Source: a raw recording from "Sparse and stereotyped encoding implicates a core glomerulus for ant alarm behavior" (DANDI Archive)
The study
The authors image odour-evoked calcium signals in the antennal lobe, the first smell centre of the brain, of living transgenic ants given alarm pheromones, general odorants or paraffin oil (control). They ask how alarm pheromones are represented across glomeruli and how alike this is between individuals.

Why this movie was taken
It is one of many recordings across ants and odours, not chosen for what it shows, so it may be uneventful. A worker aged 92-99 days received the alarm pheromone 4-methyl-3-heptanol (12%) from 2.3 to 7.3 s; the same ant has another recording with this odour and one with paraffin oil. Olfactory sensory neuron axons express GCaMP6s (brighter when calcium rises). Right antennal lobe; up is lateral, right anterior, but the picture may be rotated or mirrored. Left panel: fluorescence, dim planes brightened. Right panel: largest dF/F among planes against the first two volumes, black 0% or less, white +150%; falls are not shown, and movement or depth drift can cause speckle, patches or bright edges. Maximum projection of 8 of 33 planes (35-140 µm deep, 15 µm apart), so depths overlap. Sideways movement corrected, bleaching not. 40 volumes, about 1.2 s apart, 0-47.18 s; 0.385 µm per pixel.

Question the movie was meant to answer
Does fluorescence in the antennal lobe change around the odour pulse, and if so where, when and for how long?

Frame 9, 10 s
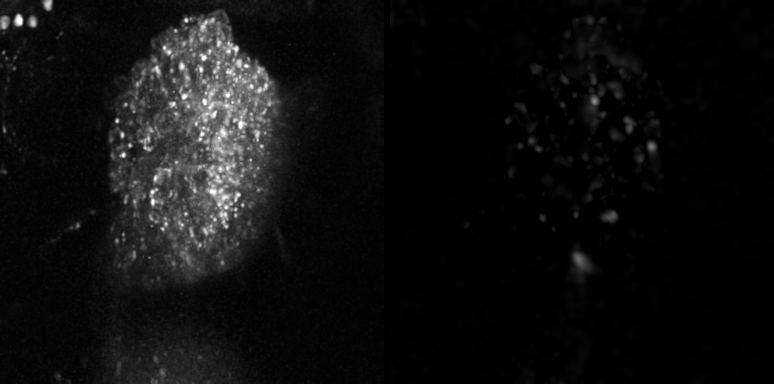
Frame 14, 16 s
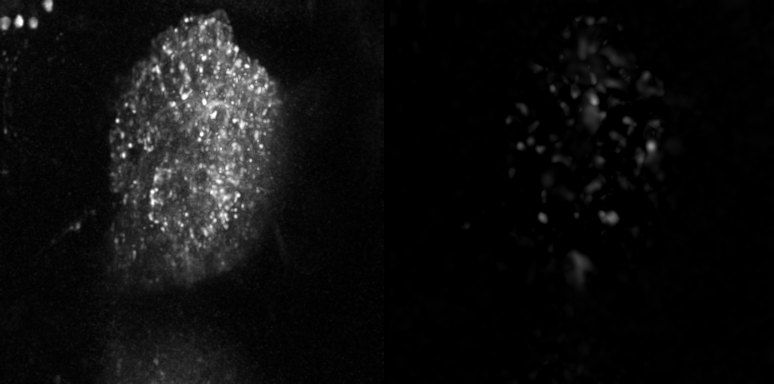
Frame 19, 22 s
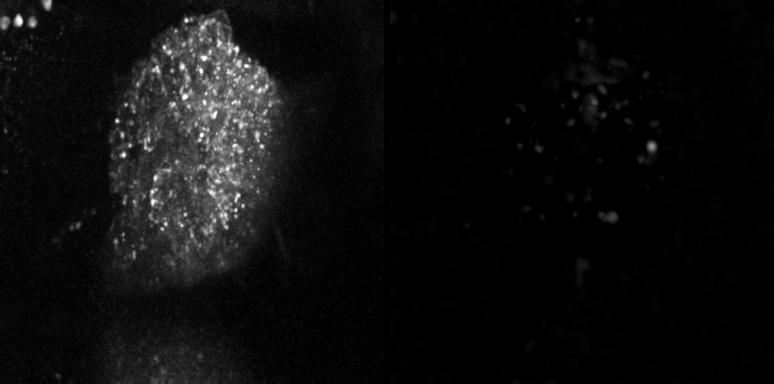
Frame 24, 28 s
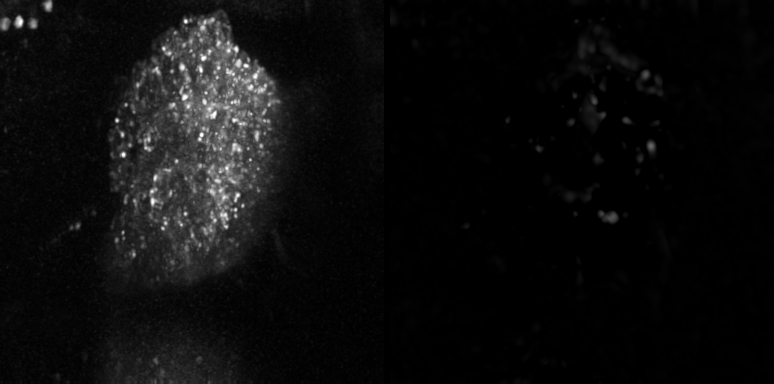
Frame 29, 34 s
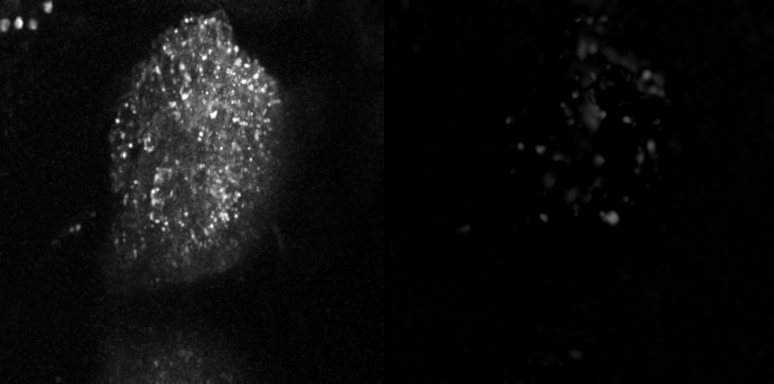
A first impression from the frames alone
Very slow calcium recovery in one small group of sensory terminals. The frames show dF/F emerging at about 7-8 s, peaking near 14-15 s, then falling smoothly to a small remnant at 47 s. It does not follow the shared drop at 22 s or the shared return at 36-40 s, and the notes report the same course in this ant's second trial. The peak comes about 7 s after nominal offset and decay lasts tens of seconds, slower than GCaMP6s decay alone is known to be. Inference: prolonged receptor drive, pheromone lingering in the sensillum, weak adaptation or slow calcium clearance in one receptor class. A single input channel with such a long tail could serve as a short-term trace of alarm.

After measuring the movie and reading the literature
One ant smell-centre spot stays active long afterwards
After a five-second puff of an ant alarm scent, one tiny group of smell-nerve endings was still faintly lit some 40 seconds later in both trials of one ant, falling about half as fast as another responding group; a similarly placed spot in one of two other ants also lasted long.

A worker clonal raider ant smelled 4-methyl-3-heptanol for five seconds. A compact spot on the anterior rim of its antennal lobe brightened and was still faintly lit at 47 s. It did so in 2 of 2 trials, within 4 px of the same place, and the second trial is so steady that almost nothing else lights up. It was absent from the one oil trial, although registration there was poor and some late speckle lay nearby. A similarly placed spot lasted long in 1 of 2 other ants; the third ant was too mobile to read.

The useful part is the contrast with a medial site. Both start within about one volume, at 7.3-8.5 s. The displayed signal halves 17 s after its peak at the spot and 8.5-9.7 s after at the medial site. The movie bleaches, and correction with non-responding tissue gives 16.9 against 7.3 s in both trials. Not every measure agrees: a cruder ratio separates them only in trial 2, and five drifting sites in the main movie last longer, though all were raised before the response.

The cause is not settled, because the odour was not measured. Indicator decay alone fails: the medial site has the same indicator. Lingering odour is likely to contribute, since responses start late. But lingering odour reaches both sites. I therefore fitted a shared odour with different sensitivities; adding a slow filter at the spot fitted better in both trials. This favours slower kinetics at the site, about 60%, over sensitivity alone, about 28%. Two results hold this back: the trials disagree on how much is odour and how much is filter, and the other ant's spot rises fast. Receptor, sensillum or terminal calcium cannot be told apart, and the idea of an alarm trace is untested.

The panels are maxima over eight planes, which can make speckle but are unlikely to make one odour-locked course at one place twice. They do prevent calling the 3 um core a glomerulus.

The source article was not accessible. The nearest paper opened, PMC11265976, describes plots of time courses for six alarm glomeruli and re-uses the 90-day data, so this site may be shown; I found no statement of such a tail in the passages read. Prolonged sensory-axon responses are known in flies and carried no odour identity there (PMC5960692). What is left as new is a long tail at one site and its contrast with another, in one ant: a repeatable case of a known kind.

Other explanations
1. Lingering odour read by a more sensitive channel, no special kinetics: about 28%. For: response starts seconds after the nominal trigger, whereas signal in the isopropanol movie rises at about 3.6 s (other ant, undiluted, partly movement); the other ant's fast rise fits it. Against: model comparison in 2 of 2 trials.
2. Drift, motion, bleaching or projection artefact: about 5%. For: max over planes is rectified, and planes can swap. Against: same place in a quiet trial, onset shared with the medial site, visible in the left panel, absent in oil, survives correction.
3. GCaMP6s decay alone: about 3%. Against: same indicator halves in 7-10 s at the medial site.
4. Damage or overload of one axon: about 4%. For: bright core only about 3.3 um wide. Against: flat baseline before both pulses and a similar site in another ant.
Short-term alarm trace: untested; no downstream or behavioural data.

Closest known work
Nearest opened: PMC11265976. Same preparation, transgene and odour; few stereotyped alarm glomeruli; slower PGb decline to 3-hexanone with age. Left as new: a tens-of-seconds tail to 4-methyl-3-heptanol at one site and its contrast with a second site, counted in one ant.
PMC5960692 (opened): Drosophila ORN axon calcium on/off/prolonged (medians 25/44/27%), so prolonged axonal responses are a known kind. Differs: fly, 10 s stimuli, mostly back to baseline within the 20 s recording; post-odour ORN patterns carried no odour identity.
PMC6581506 (opened, passages): Drosophila ORN terminal calcium stays sustained during stimulation, unlike firing. Differs: ongoing stimulation.
PMC4994068 (opened, passages): strong odour prolongs OSN firing, sharpened presynaptically by GABA. Differs: seconds, not tens of seconds.
PMC3414785 (abstract only): an esterase alters pheromone response dynamics in flies; no ant data.

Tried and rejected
Sensitivity-only shared-odour model: worse in both trials, so I withdrew my earlier ranking that put it first.
Blind peak search: trial 2 gave only the rim spot and the medial site; oil none; main ten, most already raised at 2.4-6 s. A slightly different window missed the dim medial site in trial 2 and returned one at x 178, y 90 (8.5 s wide).
Persistent spots x 221, y 217 (main) and x 251, y 107 (rec_15995433): the first is absent in trial 2, the second unmatched; probably drift, the second not proved so.
Core versus tail of the spot: tail dim, bleaching clips it at zero, trial-2 mask empty; no claim.
Projection: each panel is a maximum over 8 planes 15 um apart and dF/F is relative to two volumes. This can create lasting speckle and hides which plane carries the signal, so "glomerulus" is inferred; it is unlikely to place the same odour-locked time course at one site twice.
rec_15995895 rejected as a test (jumpy). Last literature search refused by limit.

